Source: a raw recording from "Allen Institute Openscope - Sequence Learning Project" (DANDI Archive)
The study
Head-fixed mice on a running wheel passively watch three 2 s greyscale natural movie clips (A, B, C) during two-photon imaging of four visual cortical areas at two depths each. Random-order sessions precede and follow training with the repeated sequence A-B-C, to ask whether neurons come to predict a learned sequence and whether this is common to several areas.

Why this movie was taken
It is one of many recordings, not chosen for its content. It is a random-order session with three earlier training sessions on record, 14 min in. Awake male mouse 680787, 103 days old, Cux2-CreERT2;Camk2a-tTA;Ai93(TITL-GCaMP6f); lateromedial area (LM), 163 µm deep. GCaMP6f in upper-layer excitatory neurons brightens when a cell fires. Left: fluorescence, fixed contrast. Right: same field as dF/F against each pixel's median in this clip, black 0% to white +29%; steady brightness is removed and flickering speckle is noise. 142 frames over 59.26 s, about 0.42 s apart, each averaging 4 raw frames, so fast timing is blurred; motion-corrected, cropped, smoothed. Pixel 1.21 µm. Stimuli run back to back, 2 s each; grey (blank) starts at 0.8, 12.8, 24.9, 32.9, 52.9 and 58.9 s, with clips otherwise. Recorded running speed 0 throughout.

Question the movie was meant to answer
Which cells, if any, change brightness, when, and does this relate to the clip or grey screen shown?

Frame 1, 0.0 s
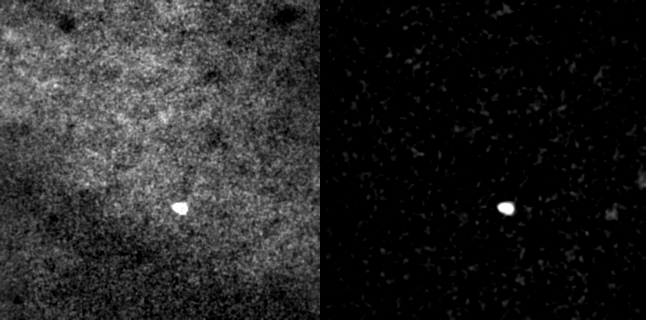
This is layer 2/3 of the lateromedial area, a higher visual area that receives direct input from primary visual cortex. Its Cux2 excitatory neurons combine that feedforward drive with local recurrent and feedback input, under inhibition from interneurons that are not labelled here. When a neuron spikes, calcium enters through voltage-gated channels and binds GCaMP6f, which brightens within tens of milliseconds and fades over several hundred, so each flash is a smoothed trace of a spike burst. Upper-layer neurons typically fire sparsely, each to few stimuli. The experiment asks which cells respond to each clip or to grey, and whether learning a sequence leaves predictive activity; this random-order minute can show responses, but cannot by itself test learning.

Now, late in a movie clip and 0.8 s before grey, one neuron is strongly active: a compact, soma-sized body saturates both views, so its calcium is well above its own median, not merely steadily bright. Its onset predates the recording, so I can't tie it to the clip yet. Two faint patches on the far side of the field may be weakly active cells. The rest is dim neuropil with quiet somata barely distinguishable, and the dark round gaps are probably vessels.

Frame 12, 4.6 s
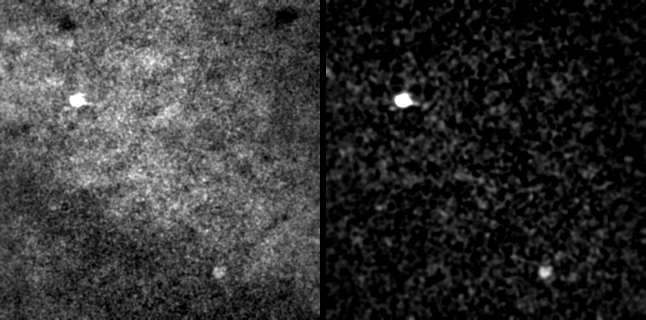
The local network goes quiet during grey and becomes active again as clip B plays. The first neuron fell from saturation to background by the start of grey, so its burst had ended and calcium was being pumped out while GCaMP6f released it; one such event cannot show that it preferred that clip. No cell flashed strongly in the grey frames.

About 0.6 s into B, at 3.4 s, two small cells on opposite sides of the field brighten modestly. At about 1 s a third takes over in mid-field, and it is gone by 4.6 s. By then, 1.8 s into the clip, another neuron saturates, with a short process probably marking a proximal dendrite filled with calcium, and a distant cell responds more weakly. The separate timing fits cells tuned to different moments of the clip, but spontaneous firing remains possible without repeats. The field-wide signal rises from 3.4 s, dips at 4.2 s and returns by 4.6 s. Axons and dendrites driven together could cause this, but the 3.4 s rise is as large in dim tissue, so scattered or stray light may contribute.

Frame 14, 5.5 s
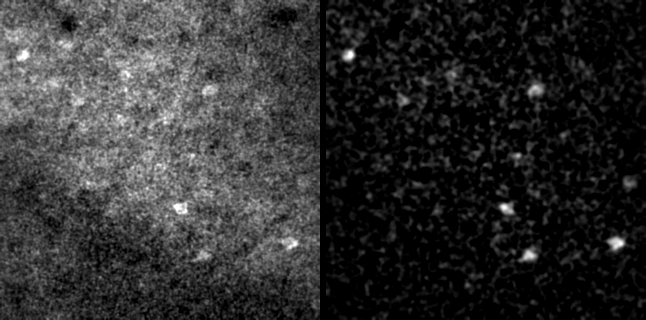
The active set of neurons turns over as clip B gives way to clip A at about 4.8 s. The neuron that had saturated dims by 5.0 s and leaves only a faint trace by 5.5 s, so its strong firing has ended while calcium is extruded and GCaMP6f unbinds. The weaker distant cell has also faded. A different mid-field neuron brightens at 5.0 s, about 0.2 s into A, and is nearly gone at 5.5 s, a brief burst.

By 5.5 s, about 0.7 s into A, at least five other somata have brightened together, scattered across the field. This is the broadest recruitment so far. One of them, beside the dim tissue, sits exactly where the saturated neuron of 0.0 s was, which was also firing during clip A. That is the first hint of a repeated response, though two events could still coincide by chance. The rest fits shared visual drive reaching cells with similar tuning; their scatter is expected, since mouse visual cortex mixes tunings locally. Neuropil dF/F falls back at 5.0 s, so this is not a uniform brightening of the tissue.

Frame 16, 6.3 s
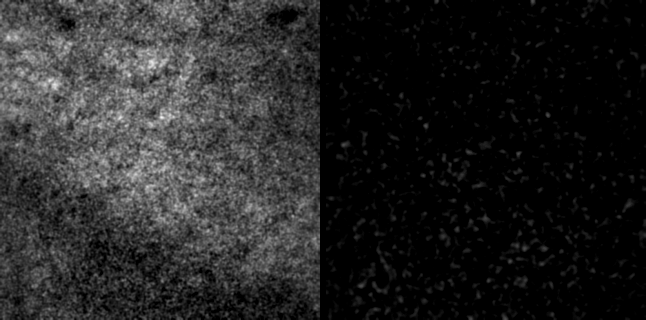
The group of neurons recruited early in clip A falls silent within a frame or two, and activity passes briefly to other cells. By 5.9 s most of that group is back near baseline. The border neuron still glows as a ring, because GCaMP6f fills the cytoplasm but is largely kept out of the nucleus, and the far-side cell lingers faintly. This staggered fading fits short bursts ending while calcium is cleared. Meanwhile a previously quiet neighbour saturates, about 1.1 s into the clip, and a cell cut off by the field edge brightens. Both could be responding to later clip content.

At 6.3 s no cell is visibly active, although the clip is still playing, and neuropil dF/F drops across the field. The bright neuron vanishes in 0.4 s, as the earlier mid-field cell nearly did, so a brief burst followed by clearance is enough. Tissue texture is unchanged as the signal falls, which argues for a real drop in shared input, through weaker late-clip drive or inhibition, more than for movement of the tissue.

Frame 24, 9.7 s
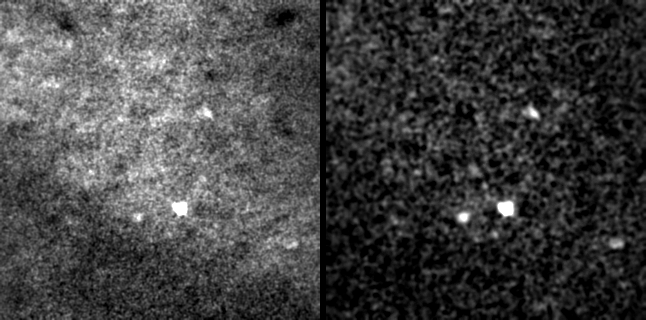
Upper-layer neurons fire little for most of clip C, from 6.8 s, until a small group comes on at its end; clip A then recruits the cells it recruited before. At 7.6 and 8.0 s there is no clear responder. By 8.4 s two distant neurons glow. At 8.8 s, right at the clip change, they have gone dark and an upper mid-field neuron saturates, with a weaker cell at the far edge. Visual latency leaves almost no time for the new clip to act, so late C content probably drove them.

At 9.2 s, about 0.4 s into A, the same mid-field neuron that fired at 5.0 s saturates. At 9.7 s it has faded and four others are active: the border neuron of 0.0 and 5.5 s, now saturated, a smaller neighbour, the far-side cell of 5.5 s and one more distant cell. Two presentations of A have now drawn the same neurons in the same order, which spontaneous firing would not readily produce. Neuropil dF/F rises too, most strongly in the brighter tissue, as expected if many axons and dendrites share the input.

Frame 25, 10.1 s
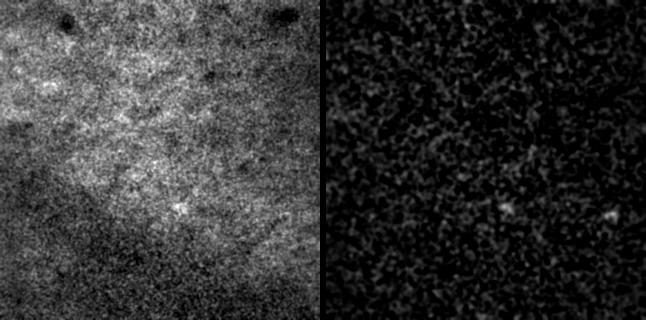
The group of neurons active at 9.7 s stops firing strongly within about 0.4 s, 1.3 s into clip A. The border neuron keeps only a weak glow, its smaller neighbour and the two more distant cells are back at background, and one other cell, near the far side of the field, brightens faintly. That cell sits well apart from the distant cell that faded, while the residual soma has stayed in place, so a different neuron has taken over and the tissue has not drifted sideways. Short bursts ending as calcium is extruded, perhaps helped by local inhibition, would produce this.

Neuropil dF/F also falls across the whole field, from its high point 0.4 s earlier, while tissue texture stays the same, so shared input has probably dropped. The recruitment at 5.5 s collapsed in the same way, and that was also clip A with the border and far-side neurons among the active cells. The waning is therefore part of a repeated response, and probably follows what the clip shows at this point.

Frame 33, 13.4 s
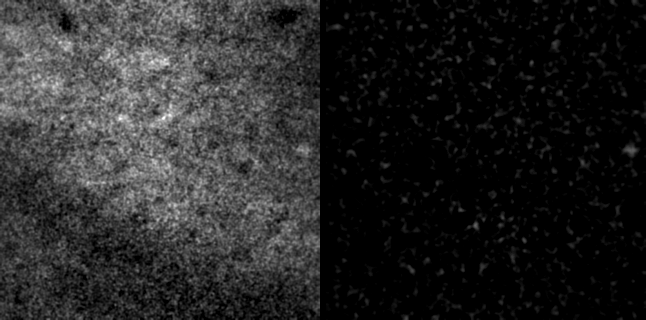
Neurons fire sparsely through the end of clip A and most of clip C, then a small group fires as C ends and the screen turns grey. The two cells still glowing at 10.1 s are at background by 10.5 s. After C starts at about 10.8 s only weak signals appear, including a faint cell at the field edge at 11.3 s.

At 12.6 s, about 0.2 s before grey, the upper mid-field neuron is already bright, with one distant cell. At 13.0 s it still glows, and the far-edge neuron has saturated. Its firing began before grey, so it is not answering the clip's offset. Both cells also fired at the end of the previous C, at 8.8 s, when clip A followed instead of grey. Late C content is therefore the likelier drive.

By 13.4 s only the far-edge neuron keeps a trace, so the strong firing has stopped and calcium is being cleared. Neuropil dF/F drops across the field too, as expected if axons and dendrites lose shared visual drive, though it also fell at 10.5 s, during a clip.

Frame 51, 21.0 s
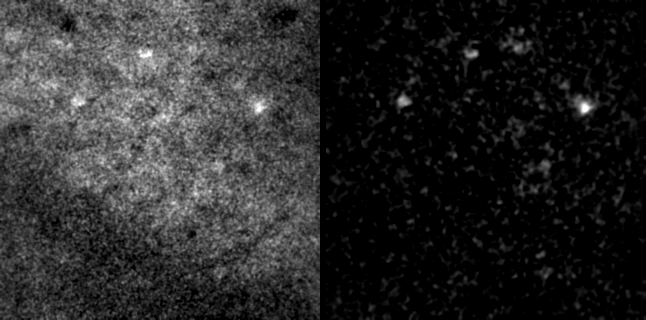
Grey does not silence this network completely, and once clips resume the cells tied to A and B fire again in turn. In grey, one cell near the field edge flashes at 13.9 s and a mid-field neuron glows at 14.7 s.

Clip A then plays twice, from 14.8 and 16.9 s, and both times the familiar order returns: the mid-field neuron at 15.1 and 17.2 s, then the far-side, border and small neighbouring cells at 15.6 and 17.6 s. The far-side cell is dark between, so it fires anew. The border neuron is weaker the second time while its neighbour is stronger, so they are separate somata with independently varying strength. By 18.5 s all is nearly quiet, although A is still on.

In clip B, the distant cell of 3.4 s saturates at 19.3 s, and an irregular source, perhaps a soma with its dendrite, lights up at 19.8 s. At 20.6 s, 1.7 s in, the saturating neuron of 4.6 s and its distant partner fire again at the same point of the same clip. At 21.0 s its trace remains as another far-side cell saturates.

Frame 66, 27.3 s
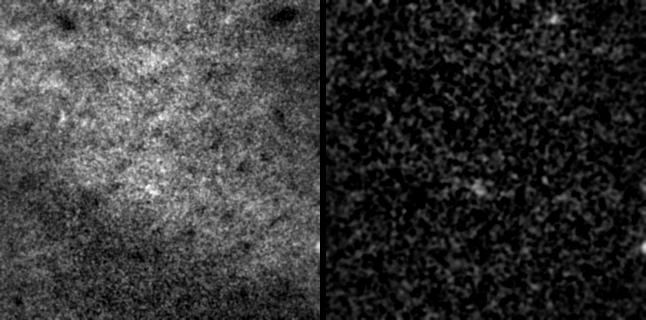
The network falls quiet when grey replaces the movie and re-engages when a clip returns. Within clip B, the strongest cell from 21.0 s is only a trace by 21.9 s. Its far neighbour, dark at 21.4 s, glows again and is bright at 22.7 s, so it fires anew about 1.8 s into B, as at 4.6 and 20.6 s.

Clip A then brings the mid-field neuron to saturation at 23.1 s, the fifth A in a row in which it has fired near onset. The border neuron shows only a faint ring at 23.5 s, so its timing holds while its strength varies. At 24.0 s a cell cut off by the field edge joins, and by 24.4 s another glows beside the dim tissue.

From 25.2 to 26.5 s, in grey, no soma stands out and neuropil dF/F is low. By 27.3 s, 0.4 s into clip C, another edge-cut cell brightens, with two weaker ones. The field brightens too, but about as much in vessel-shadowed tissue as in bright neuropil, so stray or scattered light may contribute besides returning input. Cells were active around the previous grey, so grey lowers the odds of firing at most.

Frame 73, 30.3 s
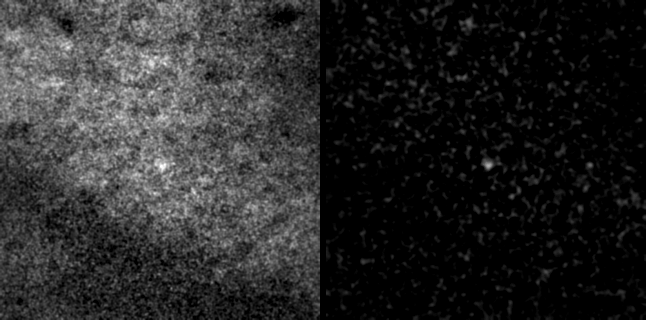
The local network responds in small, changing sets of neurons through clip C and into clip B. The edge cell bright at 27.3 s still glows at 27.7 s and is nearly gone at 28.2 s as calcium is cleared; its two weaker partners have already faded. By 28.6 s, late in C, the upper mid-field neuron glows weakly with another cell.

At 29.0 s, as C gives way to B, the far-edge neuron saturates, the upper mid-field cell is still lit and a small mid-field cell brightens. The first two also fired at the ends of the two earlier C clips, with different stimuli following, so they are tied to late C content. At 29.4 s the far-edge and small mid-field cells are only fading remnants of this; the third active cell, in the dim tissue, is a true early-B responder, as at 3.4 and 19.3 s.

At 29.8 s, 0.9 s into B, a neighbouring mid-field neuron saturates. It stays in place and dims at 30.3 s, as expected for calcium clearance, and it fired in the middle of B at 3.8 and 22.3 s too. It lies close to, but apart from, the weak cell of 27.3 s. Neuropil at 30.3 s is low despite the ongoing clip.

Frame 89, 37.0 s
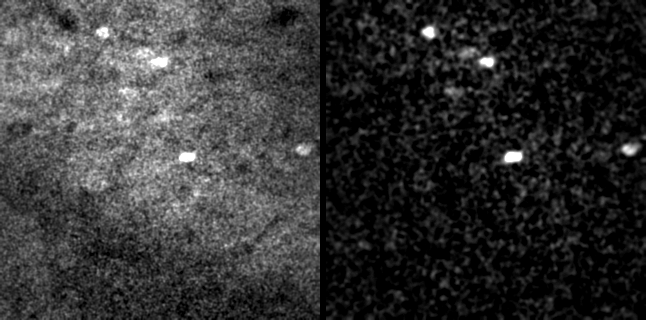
Clip B drives its late cells twice, grey silences the network, and clip C recruits a group almost at once when it returns. At 30.7 s, 1.8 s into B, the neuron with the short process saturates again with its distant partner and a cell at the field margin. At 31.1 s, just into the next B, two adjacent mid-field neurons saturate. The process-bearing neuron returns at 32.4 and 32.8 s, late in that B too.

By 33.6 s, 0.7 s into grey, no soma stands out and neuropil dF/F is low, so drive has fallen. At 35.3 s, 0.4 s into C, three cells near one margin and an edge-cut neuron brighten strongly while the field brightens; the edge-cut neuron and one of the others also lit at 27.3 s, at the same point of C. Only the edge-cut cell stays saturated at 35.7 s.

The upper mid-field neuron is lit by 36.6 s, before C ends. At 37.0 s it saturates with the far-edge cell, as at the end of earlier C clips. The mid-field neuron saturating beside them is instead the usual early-A cell, since A began at 36.9 s, and one more neuron joins.

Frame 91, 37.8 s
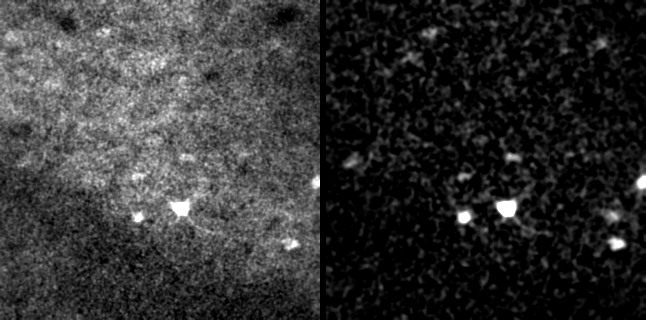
Activity passes from one group of layer 2/3 neurons to another during the first 0.9 s of this clip A. Two of the neurons saturated at 37.0 s, including the early-A mid-field cell, stay saturated at 37.4 s and have dimmed markedly by 37.8 s, while the third is already near background at 37.4 s. The longer signals could mean continued firing after clip onset, or strong bursts whose decay is hidden by saturation.

The far-side cell saturates at 37.4 s and is still bright at 37.8 s. The border neuron first shows a weak cytoplasmic ring, then saturates, so its firing probably intensified over successive frames. A thin process, probably a dendrite, lights up with it; backpropagating spikes could carry calcium entry there. By 37.8 s its small neighbour and a neuron cut off by the field edge have joined. The same cells fired in the same order, mid-field, then far-side, then the border pair, in earlier A clips at 9.2 to 9.7 and 15.1 to 15.6 s. Staggered onsets locked to one clip fit its changing content better than a single onset response or a spontaneous event.

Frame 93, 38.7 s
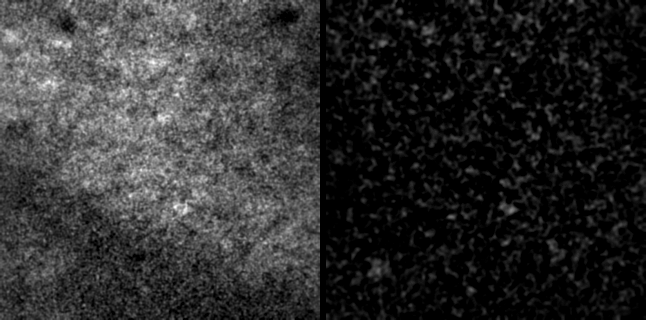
The larger group recruited by this clip A now falls silent before the clip ends. The border neuron with the dendrite dims at 38.2 s and its process is lost first, as expected where calcium rises less and a small volume with a high surface area clears it quickly. By 38.7 s its soma keeps only a faint cytoplasmic trace in the same place, fitting calcium clearance after a burst. Its small neighbour and the lower far-side cell are already near background at 38.2 s, while the cell beside the latter and the edge-cut neuron still glow, and another, farther along the dim border, brightens briefly.

By 38.7 s, 1.8 s into the clip and before the next change, no soma stands out, yet neuropil dF/F has eased only slightly. The somatic silence therefore does not need a collapse of shared input. The border cell also faded by this point of A at 6.3 and 10.5 s, so the likeliest reason is that the content these neurons respond to has passed, with adaptation or inhibition possibly helping.

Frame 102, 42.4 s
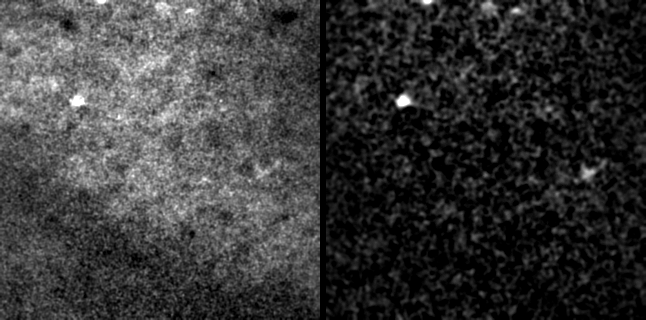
Small groups of neurons again take turns firing over two B clips, and a few cells break the pattern of one brief burst each. About 0.6 s into the first B (39.5 s), the far-edge neuron that usually fires late in C brightens strongly. It is at background by 39.9 s and glows weakly again at 41.2 s, soon after the next B starts at about 40.9 s, so it probably fired twice and is not exclusive to C. Meanwhile a neuron cut off by another edge is bright from 40.8 to 42.4 s, fitting sustained or repeated spiking that outpaces calcium clearance.

At 40.8 s, 1.9 s into the first B, the process-bearing neuron saturates with a near-edge cell, and a far-side cell follows at 41.2 s. At 42.4 s, late in the second B, the process-bearing neuron saturates once more, as in earlier B clips, and an irregular source, perhaps a soma with dendrites, glows weakly. Another cell, within the dim tissue, brightens at 39.9 s and is a trace by 40.3 s, so that region contains responsive neurons and is probably shadowed by a vessel.

Neuropil is higher at 42.4 s, late in the clip, than at 41.2 s, which argues against a dependable onset response in B.

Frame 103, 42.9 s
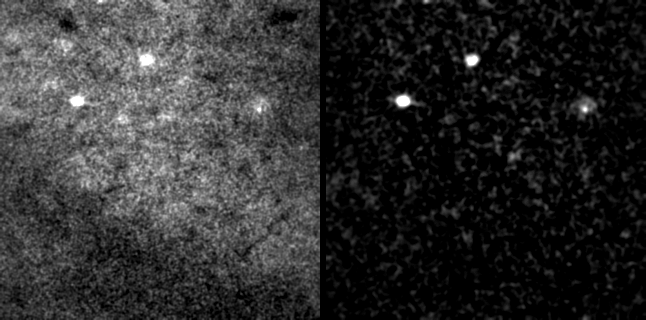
Late-B neurons are firing right as clip B gives way to clip A at about 42.9 s. The process-bearing neuron that saturated at 42.4 s stays saturated at the same size, with a short process, probably a proximal dendrite, beside it, so its spiking probably continued or its strong calcium load has not yet cleared. A second mid-field soma goes from background to saturation; it also lit at the end of B at 32.8 s. A far-side source appears as a bright core in a diffuse halo, perhaps a soma partly out of focus with a dendrite crossing the plane. It fired at earlier B endings too, at 21.0 and 41.2 s.

The sustained edge cell has dropped to a trace, and its dimmer neighbours and the irregular source are gone, fitting calcium clearance after firing ended. Neuropil dF/F falls while tissue position and texture hold steady, so shared input has probably dropped.

Visual latency leaves almost no time for the new clip to act, and these cells have fired at the end of B whatever came next, A, B or grey. Late B content is therefore the likely drive, with spontaneous firing a weaker alternative.

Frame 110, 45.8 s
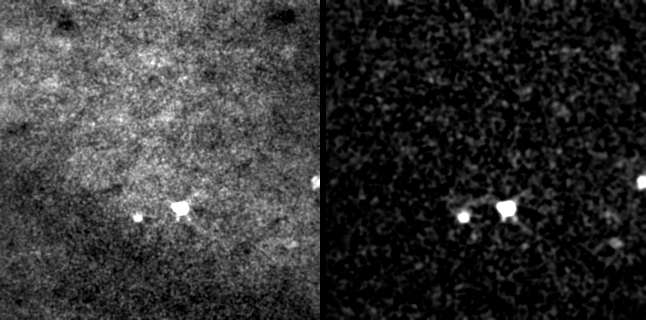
The clip-A neurons fire in nearly the same order in two consecutive A clips, as they did in the pair from 14.8 and 16.9 s, which makes their activity stimulus-locked. The late-B cells of 42.9 s fade as calcium is cleared, and the mid-field neuron glows at 43.3 s, about 0.4 s into A. By 43.7 s the border neuron, seen as a cytoplasmic ring, and its small neighbour follow. All are quiet at 44.6 s. After the next A starts at about 44.9 s, the mid-field cell is bright at 45.0 and 45.4 s, the far-side cell at 45.4 s, and then the border pair saturates at 45.8 s, with branching dendrites and the edge-cut neuron.

The pair and edge cell match those joining at 37.8 s, also 0.9 s into A. The order holds while strength does not: this time the second presentation drives the border neuron harder, whereas at 17.6 s the second was weaker. Variable gain explains this better than simple adaptation to a repeated clip. The small neighbour outshone the border cell at 17.6 s, so it is a separate small soma and not that cell's dendrite.

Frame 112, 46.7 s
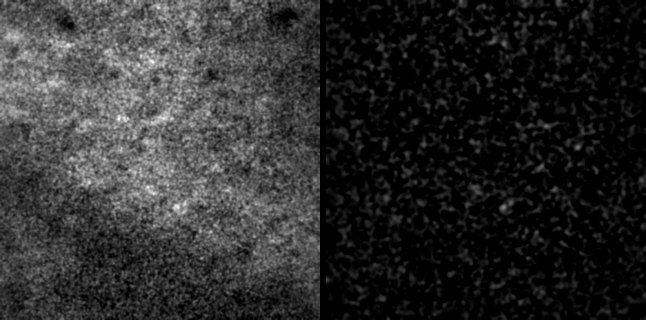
The group that fired about 0.9 s into this clip A now stops firing strongly, and no new set of cells visibly takes over before the clip ends. The border neuron is still bright at 46.2 s, but its branching dendrites are already lost, as expected where thin processes clear calcium fast. By 46.7 s only a faint, uneven cytoplasmic trace remains in the same place. The edge-cut cell dims alongside it and reaches background, and a weak far-side source shows only as a remnant at 46.2 s.

The small neighbour drops from saturation to near background in one frame, while the border soma stays bright, so the two keep separate time courses, as expected of two cells whose bursts ended at different moments.

The fading closely matches 38.2 to 38.7 s, also 1.3 and 1.8 s into A, which strengthens the case for a repeated stimulus-locked response. The evidence is only partly independent, because similar bursts would clear at similar rates anyway. Neuropil dF/F eases back to its usual level with tissue texture unchanged, so inhibition or weaker late-clip drive may contribute.

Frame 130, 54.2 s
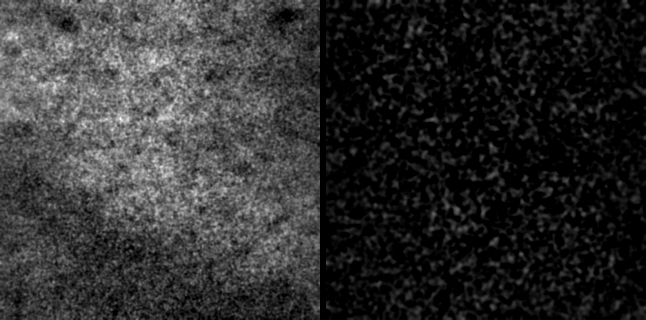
Clip C draws a different set of neurons from A and B, then the network falls quiet in grey. At 47.9 s, about 1 s into B, the field signal is raised but the border pair and its edge-cut companion are silent, as expected of cells that have fired only in A. The process-bearing late-B neuron brightens at 48.8 s and more weakly at 50.4 s, and a cell near the border with a weak neighbour glows at 49.2 s.

At 51.3 and 51.7 s, early in C, the edge-cut neuron that saturated at 35.3 s does so again; it lies apart from the A clip's edge cell. Another neuron saturates at 52.5 s. By 53.0 s at least five scattered somata glow. Grey began only about 0.1 s earlier, so late-clip firing probably loaded this calcium. The far-edge and upper mid-field cells among them sit where they did at the ends of earlier C clips, a repeated late-C response.

Two other cells brighten at 53.4 s, 0.5 s into grey; one, near the field edge, also flashed in grey at 13.9 s. By 54.2 s no soma stands out, yet neuropil stays near its usual level, so grey does not always lower both.

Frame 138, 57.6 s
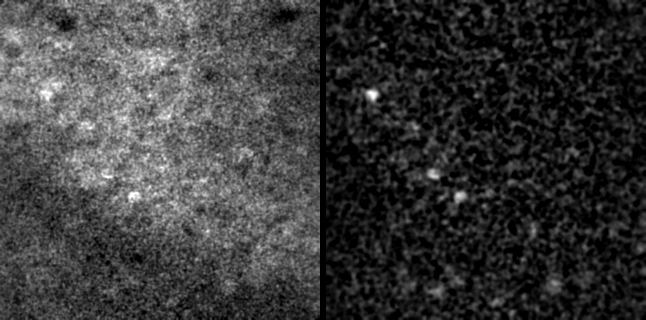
The network stays silent to the end of grey (54.6 s), then clip A drives its usual neurons in order. The mid-field neuron saturates at 55.1 s, about 0.2 s after the movie returns. By 55.5 s the large border neuron saturates, with its small neighbour and a distant cell. At 55.9 s, 1.0 s into the clip, the neighbour has strengthened and the edge-cut neuron has joined.

This repeats the responses of 37.0 to 37.8 s and 45.0 to 45.8 s, at the same points of A. The fading matches too: by 56.3 s the large soma is still bright, while the neighbour and edge cell have dimmed. The sequence has now followed B, C, grey and A itself, so carry-over from the preceding stimulus cannot explain it and drive by A can.

Clip C, from about 56.9 s, recruits other cells. One mid-field neuron glows at 57.2 and 57.6 s and two more join. The field brightens sharply at 57.6 s, but as much in dim vessel-shadowed tissue as in bright neuropil, so stray or scattered light may contribute alongside shared visual input.

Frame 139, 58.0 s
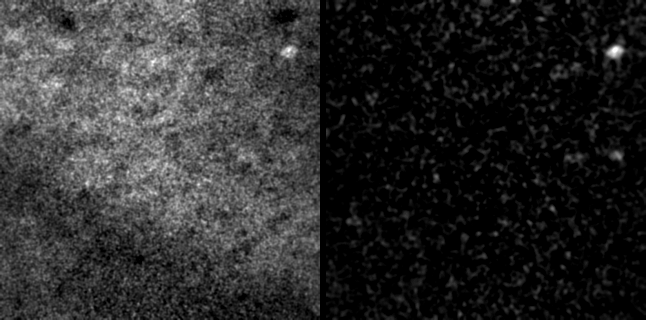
The active set of neurons turns over about 1.1 s into this clip C: the three mid-field neurons of 57.6 s stop firing strongly as a far-side neuron saturates. A weaker cell also brightens on that side, perhaps with a faint neighbour. Two of the mid-field cells leave only noise-level traces, in the same places, and the third is at background, so sideways drift doesn't explain the handover. Short bursts ending while calcium is cleared, with new clip content driving the far-side neuron, would fit.

The field-wide brightening of 57.6 s is gone within 0.4 s, mostly by an equal fall in dim and bright tissue, so it says little about inhibition or shared input. Tissue texture is unchanged, so the loss of the somata is unlikely to be a focus change. Recruitment by 0.7 to 0.9 s into a clip and collapse soon after also occurred around 5.5 and 9.7 s, but those were clip A with other cells, so only the general pattern is shared. Grey is still 0.9 s away, so it did not cause this quieting.

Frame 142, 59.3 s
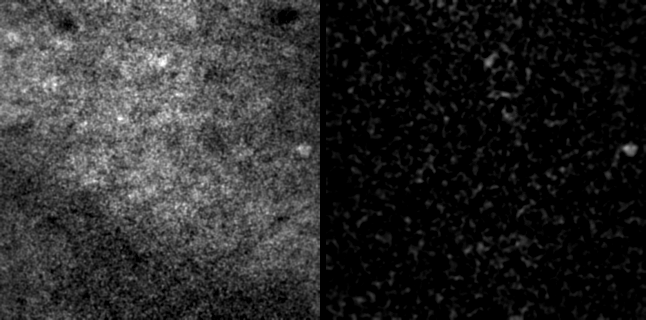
Several layer 2/3 neurons fire in the last moments of clip C, then most fall quiet as grey takes over. The far-side neuron of 58.0 s is at background by 58.4 s, when no soma stands out. At 58.8 s, about 0.1 s before grey, an upper mid-field neuron and a small central one saturate, two others, including the far-edge neuron, glow weakly, and neuropil dF/F rises. Firing has already begun, so late-clip drive explains it better than a response to grey, although frame averaging blurs the boundary.

By 59.3 s, 0.4 s into grey, the central cell is gone and the upper one is a trace, as calcium is cleared. The far-edge neuron still glows, suggesting later or longer firing; it is a neighbour of the weak far-side cell of 58.0 s.

The upper mid-field and far-edge cells have now been active at the end of all six C clips, at 8.8, 12.6 to 13.0, 28.6 to 29.0, 36.6 to 37.0, 53.0 and 58.8 s. Grey followed only three of them, so late C content drives these neurons, and neither the switch to grey nor chance firing is needed.

